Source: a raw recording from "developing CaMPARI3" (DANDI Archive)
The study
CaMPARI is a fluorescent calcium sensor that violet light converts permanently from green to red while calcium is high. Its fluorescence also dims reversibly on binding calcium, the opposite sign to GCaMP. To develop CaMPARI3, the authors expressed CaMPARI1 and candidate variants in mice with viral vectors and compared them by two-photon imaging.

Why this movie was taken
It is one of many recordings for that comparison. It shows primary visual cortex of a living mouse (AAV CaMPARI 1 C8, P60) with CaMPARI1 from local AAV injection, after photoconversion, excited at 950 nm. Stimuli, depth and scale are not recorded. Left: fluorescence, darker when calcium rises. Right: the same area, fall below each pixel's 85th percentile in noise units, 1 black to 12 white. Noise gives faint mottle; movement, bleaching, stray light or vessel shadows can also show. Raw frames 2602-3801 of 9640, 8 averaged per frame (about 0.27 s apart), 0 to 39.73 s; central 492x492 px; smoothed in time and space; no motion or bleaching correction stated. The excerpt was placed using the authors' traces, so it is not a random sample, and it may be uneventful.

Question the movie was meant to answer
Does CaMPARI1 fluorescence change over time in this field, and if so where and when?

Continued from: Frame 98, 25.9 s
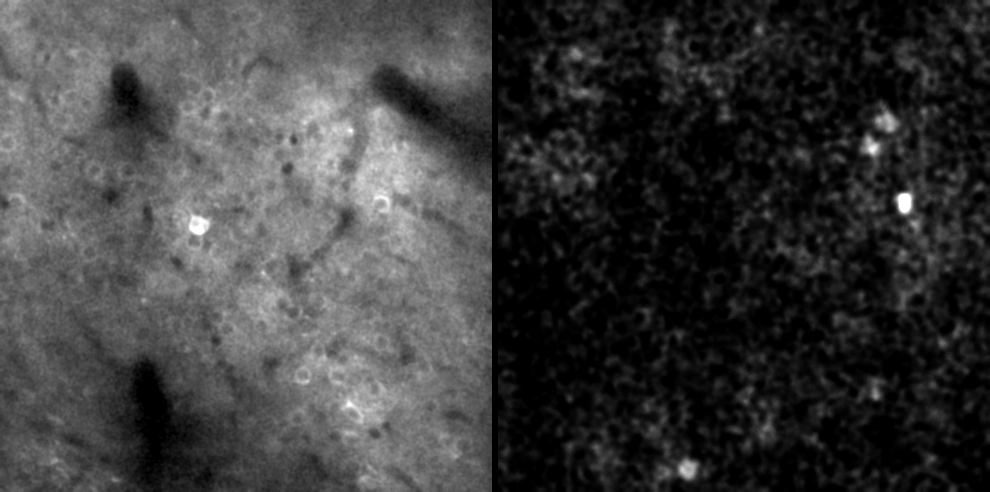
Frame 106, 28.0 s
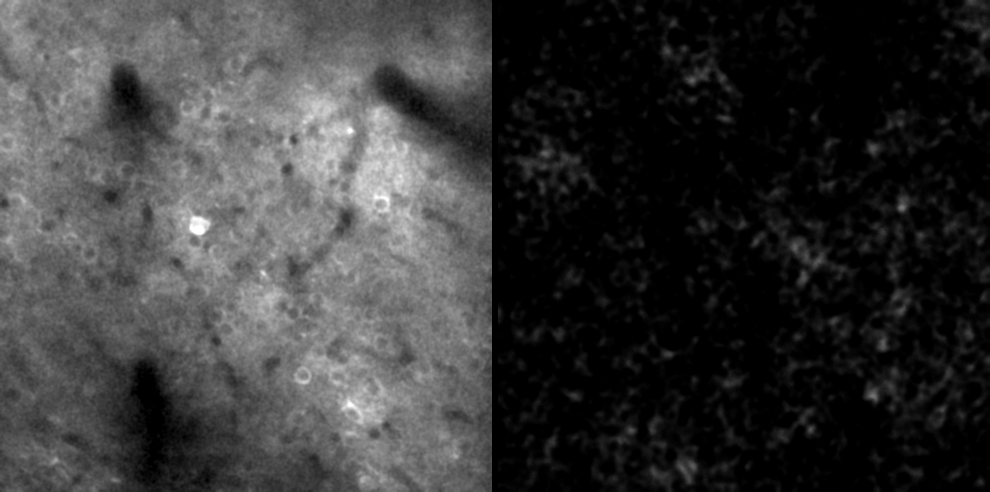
The neuron beside the bright ring probably clears its calcium over this interval, taking a dim-and-recover cycle that began near 24.8 s most of the way back. Its CaMPARI1 is dimmest near 26.1 s, about 12% below its surroundings, then brightens steadily: about 9% at 26.9 s, 7% at 27.2 s and 3 to 4% at 28.0 s. There is no true plateau. A spike burst followed by pumps and uptake would give this shape. CaMPARI1 also releases calcium slowly, at about 0.29 per second for the purified protein (PMC6202339), so the roughly two-second width does not show how long the cell fired.

The other sites follow their own courses. The patch nearest the large vessel weakens by 26.7 s, its neighbour more gradually. The bottom cell reaches about 8% near 26.4 s and still shows a 4% drop at 28.0 s. The ring-shaped cell in the lower right cluster nearly recovers by 27.2 s, then dims again to about 4% by 28.0 s, as a second calcium rise would do. Such separate timing favours independently active cells over one shared shift.

The background dimming peaks near 26.4 to 26.7 s and lifts by 28.0 s, overlapping the recoveries, but the cells' drops are measured beyond it. The bright ring moves only with its surroundings.

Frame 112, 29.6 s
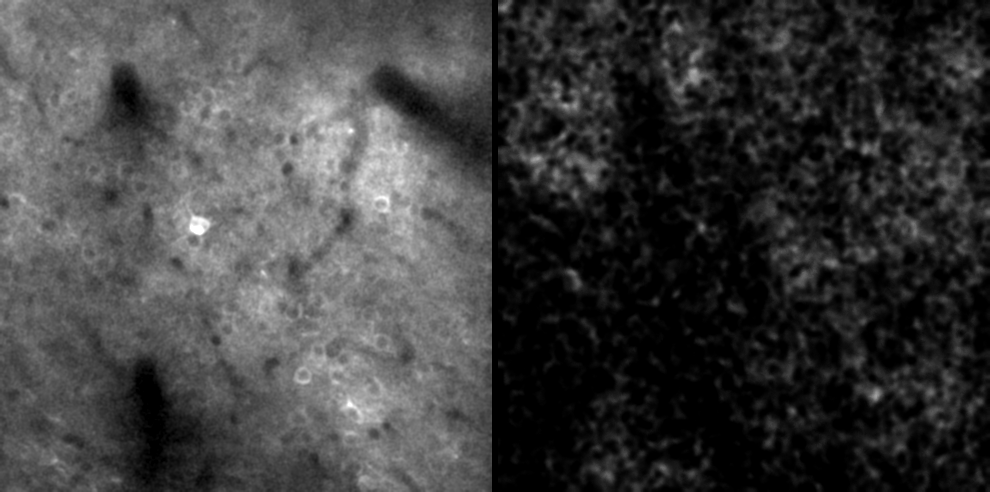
The neuron beside the bright ring finishes recovering: its last trace of dimming fades to baseline by about 29 s, as calcium clearance after firing would predict. When the surrounding tissue dims again, this cell makes no separate soma-shaped drop, so there is no sign of a second burst.

A ring-shaped cell in the lower right cluster is now the active candidate. It had dimmed near 25.3 s and recovered by 27.2 s. It now reaches a second, equally deep drop of about 5% beyond its surroundings at 28.3 to 29.3 s, while the field is clear. Two separate cycles in one cell favour repeated calcium rises over a lasting displacement. The bottom cell's longer drop fades to about 1% by 29.6 s.

The cortex nearly returns to baseline at 28.5 to 28.8 s, then dims from 29.1 s and quickly by 29.6 s, most in the upper left and along the right side, least left of centre and in the lower left. Shared input to neuropil could do this, but the interior of the large vessel dims at the same time, so a loss of light through blood is likely to contribute. An irregular patch near the thin vessel's end persists too, and is less cell-like.

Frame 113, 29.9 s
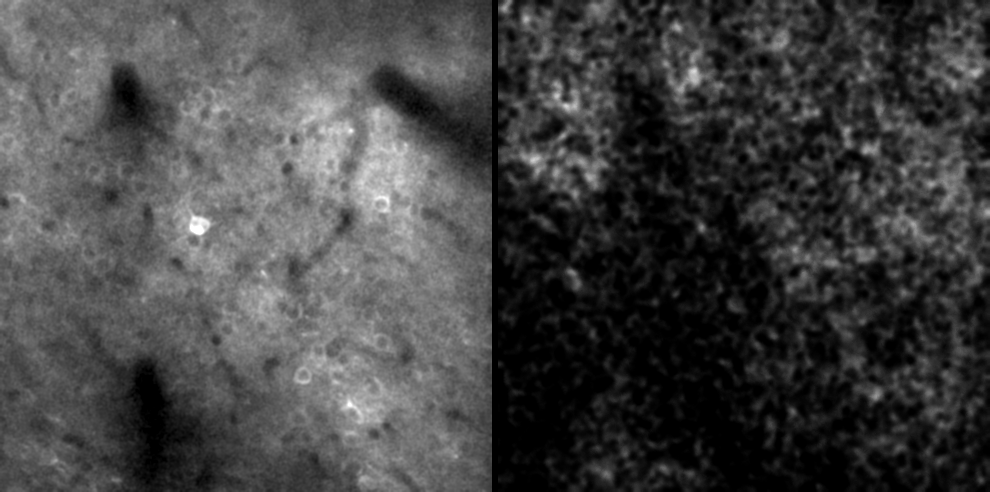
The cortex dims further over this third of a second, continuing the episode that began near 29.1 s. The drop deepens most across the upper half and along the right side, while tissue left of centre and toward the lower left stays quiet. Its texture grows mostly in place rather than travelling, with the same small peaks beside the upper end of the thin vessel and near the upper left vessel shadow. Shared input raising neuropil calcium would build this way, but so would an uneven loss of light, and temporal smoothing carries texture between frames. The interior of the large vessel, where blood carries no sensor, darkens as the tissue does, so neuronal calcium is unlikely to be the whole explanation.

No new neuron joins as a distinct responder. A small patch beside the bright ring strengthens only in step with its surroundings, which is no evidence of a second burst. The cell in the lower right cluster begins to recover from its second drop, easing from about 5% to 4% while the field dims. Its course runs against the background, which supports its own calcium falling.

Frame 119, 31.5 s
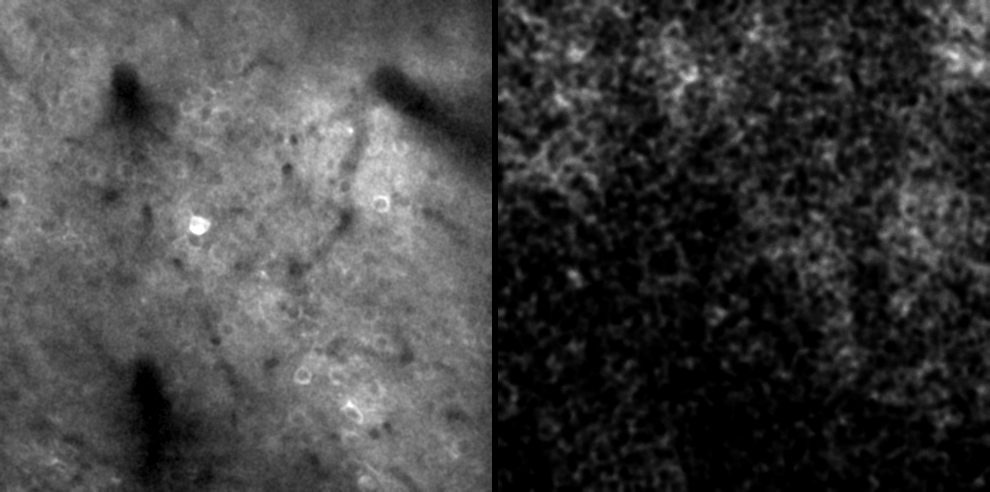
The cortex passes the peak of this dimming episode and begins a slow, uneven recovery. CaMPARI1 is dimmest in the upper left and along the right side around 30.1 to 30.4 s. The lower right then brightens first, the upper left fades from about 30.7 s, and by 31.5 s a broad patch right of the bright ring and the upper right corner stand out. Calcium clearance at different rates across neuropil could leave such a patch. The interior of the large vessel dimmed proportionally more than the tissue and recovers earlier than the corner beyond it, so blood absorption may add to the signal without explaining all of it. The rings keep their places and contrast within noise, which gives no sign of tissue movement.

The cell in the lower right cluster completes most of its second dim-and-recover cycle by about 30.7 s. Small spots outlast much of the field's recovery. One left of and below the bright, filled neuron is about 5% down near 30.9 s. It is the same left-side site that stayed dim from about 4 to 11 s, so this place dims repeatedly. Another, between the bright ring and the lower right cluster, peaks near 30.7 s and eases. A third is starting just below and right of the filled neuron. None overlies a complete ring.

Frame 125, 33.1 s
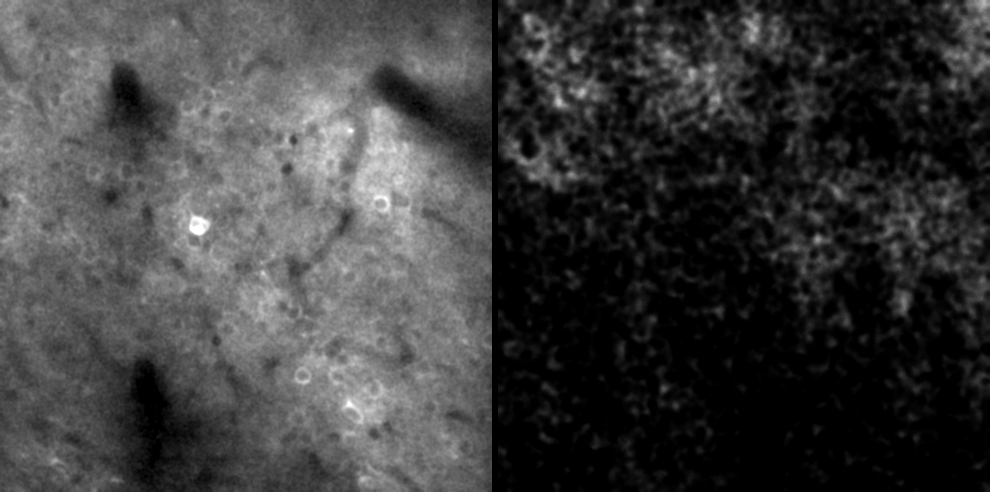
The cortex continues its uneven recovery. Tissue in the lower half and around the lower right cluster brightens almost to baseline by 32.8 s. The patch right of the bright ring and the upper right corner fade more slowly, and the upper left and upper middle hold nearly steady, still dim, from about 32.0 to 32.8 s before easing slightly. Regional neuropil could clear calcium at different rates. By now the interior of the large vessel has recovered more than the tissue around it, so the lasting patches are not simply a shared loss of light. No consistent change in the rings points to displacement.

The small spots behave differently. One below and slightly right of the bright, filled neuron, beside a dark-centred cell profile, peaks near 32.0 s at about 5% and falls by half by 33.1 s, a course compatible with a brief calcium rise in a dim cell. The left-side one fades earlier, to about half its depth by 32.3 s. The spot between the bright ring and the lower right cluster had eased near 32 s and now deepens again to about 4% by 33.1 s as its surroundings clear, making it the best current candidate, though without a distinct ring. The neuron that dimmed near 25 s shows no second burst.

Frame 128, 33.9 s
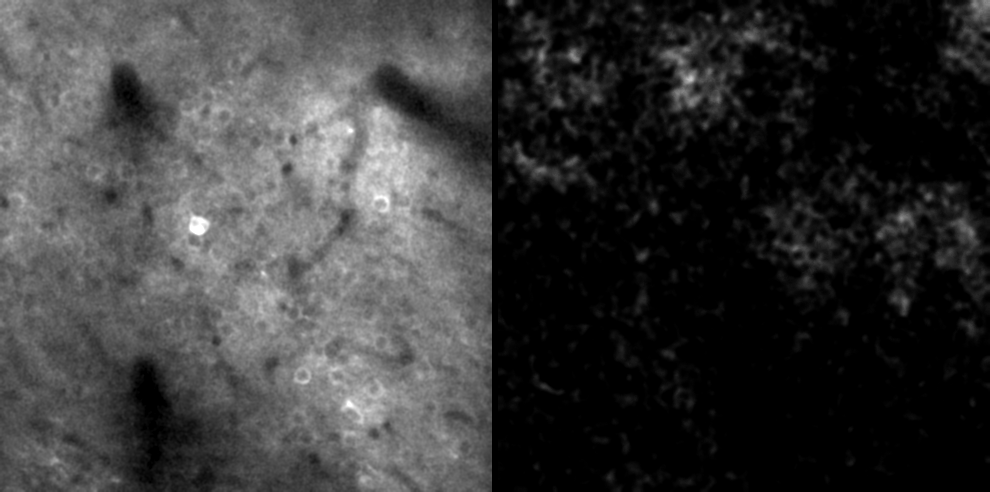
The cortex recovers further, brightening almost everywhere by 33.6 s and a little more by 33.9 s. The upper left clears most, while the lower half returns nearly to baseline. Falling neuropil calcium would do this. The upper right corner still holds some dimming after the large vessel's interior has almost recovered, so at least part of this late signal belongs to the labelled tissue itself. The cells remain in place, with no change in ring contrast beyond noise.

What remains is patchier. One irregular patch, just above the ring-shaped neurons right of the upper left vessel, fades less than its surroundings and becomes more distinct as they clear. It spans more than one soma and outlines none, so lingering neuropil calcium fits better than one firing neuron. Tissue below and right of the bright ring also stays dim. The small spot between that ring and the lower right cluster looks fainter as the background lifts, but relative to its surroundings it holds its full drop of about 4 to 5% through 33.9 s. A dim cell with raised calcium could do this, although the spot tails off a larger patch and lies on no clear soma.

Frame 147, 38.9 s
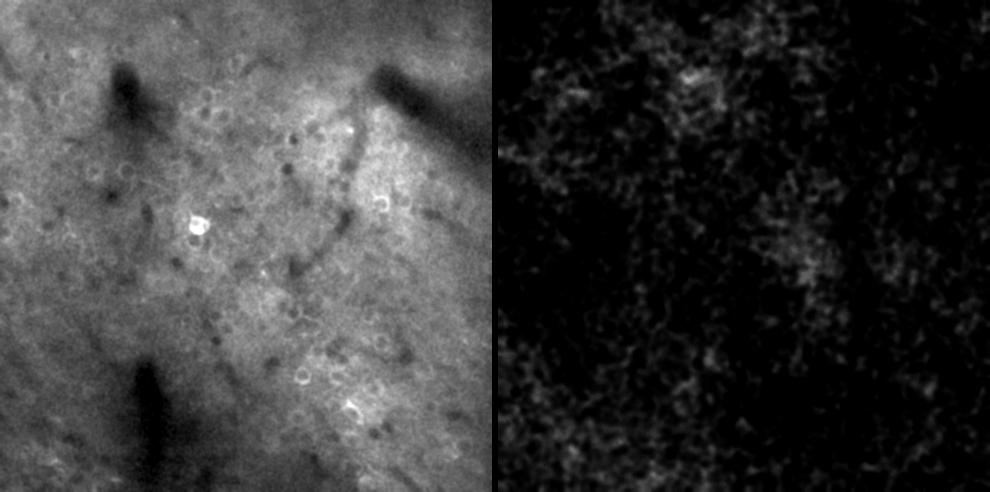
The cortex finishes one recovery and then dims again, with no neuron firing convincingly. CaMPARI1 brightens first along the right side. The small spot between the bright ring and the lower right cluster loses most of its local drop by 34.7 s, so it too made a rise and return, lasting a little over a second. By 37.3 s only weak dimming remains around the rings right of the upper left vessel, near the thin vessel's lower end and in the lower left.

By 38.1 s dimming has strengthened across the upper left, centre and lower left, is strongest near 38.4 s and eases slightly by 38.9 s. The two lasting patches strengthen in place, as neuropil repeatedly receiving shared input might. The right side and upper right corner look clear, but their fluorescence falls too, by about 4 to 5% of its level at 37.3 s. They started brighter than their own baseline, so the fall barely registers as a drop. The episode is therefore nearly field-wide. The interior of the large vessel changes little this time, so blood in that vessel is a less obvious cause than in the earlier episodes. The ring-shaped neurons show no displacement.

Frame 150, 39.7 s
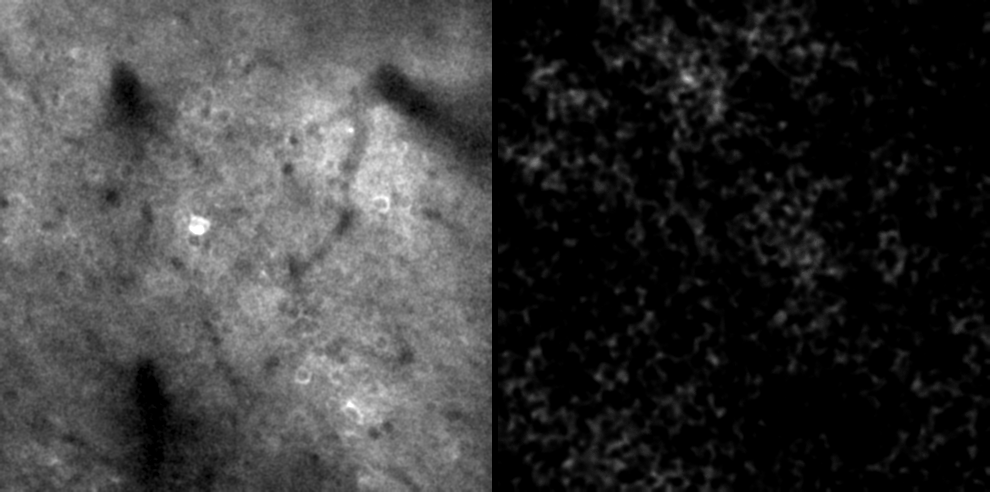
The cortex ends the excerpt still mildly dimmed, with no new neuron firing convincingly. The diffuse drop in CaMPARI1 stays in place, easing a little near the thin vessel's lower end and in the lower left. The patch above the rings right of the upper left vessel keeps a small, compact peak. A dim cell or local neuropil holding raised calcium could do this, but the peak overlies no distinct soma. A faint, ring-like outline also emerges below the bright ring by 39.5 s, too weak and brief to call a response.

The ring-shaped neurons stay in place to the end. Their rims look noisier in the last frames, which average less data in time, and this is no evidence of changing focus.

Overall, CaMPARI1 fluorescence does change here, mostly as broad regional dimming whose cause remains unresolved. The neuron beside the bright ring, dimming from about 25 to 28 s, is the strongest single-cell candidate for a calcium response. A cell near the bottom and one in the lower right cluster each dim and recover twice, which makes them the best supported by repetition.

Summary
In visual cortex, firing neurons admit calcium, which reversibly dims CaMPARI1 until pumps and uptake clear it. Ring-shaped somata, with sensor mostly outside the nucleus, sit in glowing neuropil. The field starts with only weak mottle (0 s). Slow, uneven dimming builds to about 9 s, strongest in the upper right, and clears by about 12 s. A faster, nearly field-wide drop appears at 17.6 s and lifts by 20.0 s. A third broad drop peaks near 26.5 s. Another runs from 29.1 s, peaks near 30.1 to 30.4 s and recovers unevenly, and a weak one returns at 38.1 s. Against this background, cell-sized sites dim on their own schedules. The faint neuron beside the bright ring drops about 12% below its surroundings at 26.1 s and recovers by about 29 s. A cell near the bottom dims near 3.7 and 26.4 s, and one in the lower right cluster near 25.3 and 28.5 s. The cells stay in place and their rings keep their contrast within noise, so movement is not the likely cause. In most broad episodes the blood-filled large vessel darkens too, so light loss through blood probably joins any neuropil calcium.

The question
Yes for fluorescence, partly for calcium. Compare the quiet field at 12.3 s with widespread dimming at 9.3 and 30.4 s. Weak, patchy dimming remains at 39.7 s. The clearest cellular change is in the neuron beside the bright ring: absent at 24.3 s, strong by 25.1 s, deepest at 26.1 s, about 30% of its peak at 28.0 s. Its compact shape, fixed edges and full cycle favour calcium. The bottom cell and the lower right cluster cell each complete two cycles, and a left-side site dims from about 4 to 11 s and again near 30.9 s. Briefer drops occur right of the lower right cluster (6.1 s), above that cluster (about 7 to 9.6 s), near the upper left vessel (22.1 s) and beside the filled neuron (32.0 s). The movie therefore shows where and when fluorescence changes, but not how much of the broad part is calcium. Without stimulus times, no change can be called visually evoked.

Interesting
1. The neuron beside the bright ring stays at least half dimmed for about two seconds. This could mean a sustained spike train, or a short burst stretched by the sensor, since purified CaMPARI1 releases calcium at only about 0.29 per second (PMC6202339), and by smoothing. In two other recordings of this dataset, cell-sized drops last about two to six seconds. Confidence is fairly high that it is calcium, low that it is sustained firing. Simultaneous patch recording would test it.

2. Broad dimming includes the interior of the large vessel, which loses about 15 to 29% of its light in the stronger episodes, more than nearby tissue. That vessel's measured width stays within about 3%, so dilation is not seen directly. Yet vessel interior fluorescence has been used as a sign of vessel size, and calcium-insensitive GFP dims in visual cortex in this way (PMC12119086). Confidence is high in the pattern, moderate that blood contributes. A calcium-insensitive fluorophore, with pupil and running recorded, would be the control.

3. The bright, filled neuron shows only a small drop near 4 s and no later clear response. Heavy expression might buffer calcium or impair the cell, or it may simply be silent. Confidence is low. Lower viral doses, nuclear staining and evoked spiking in filled and ring-shaped cells would distinguish these.

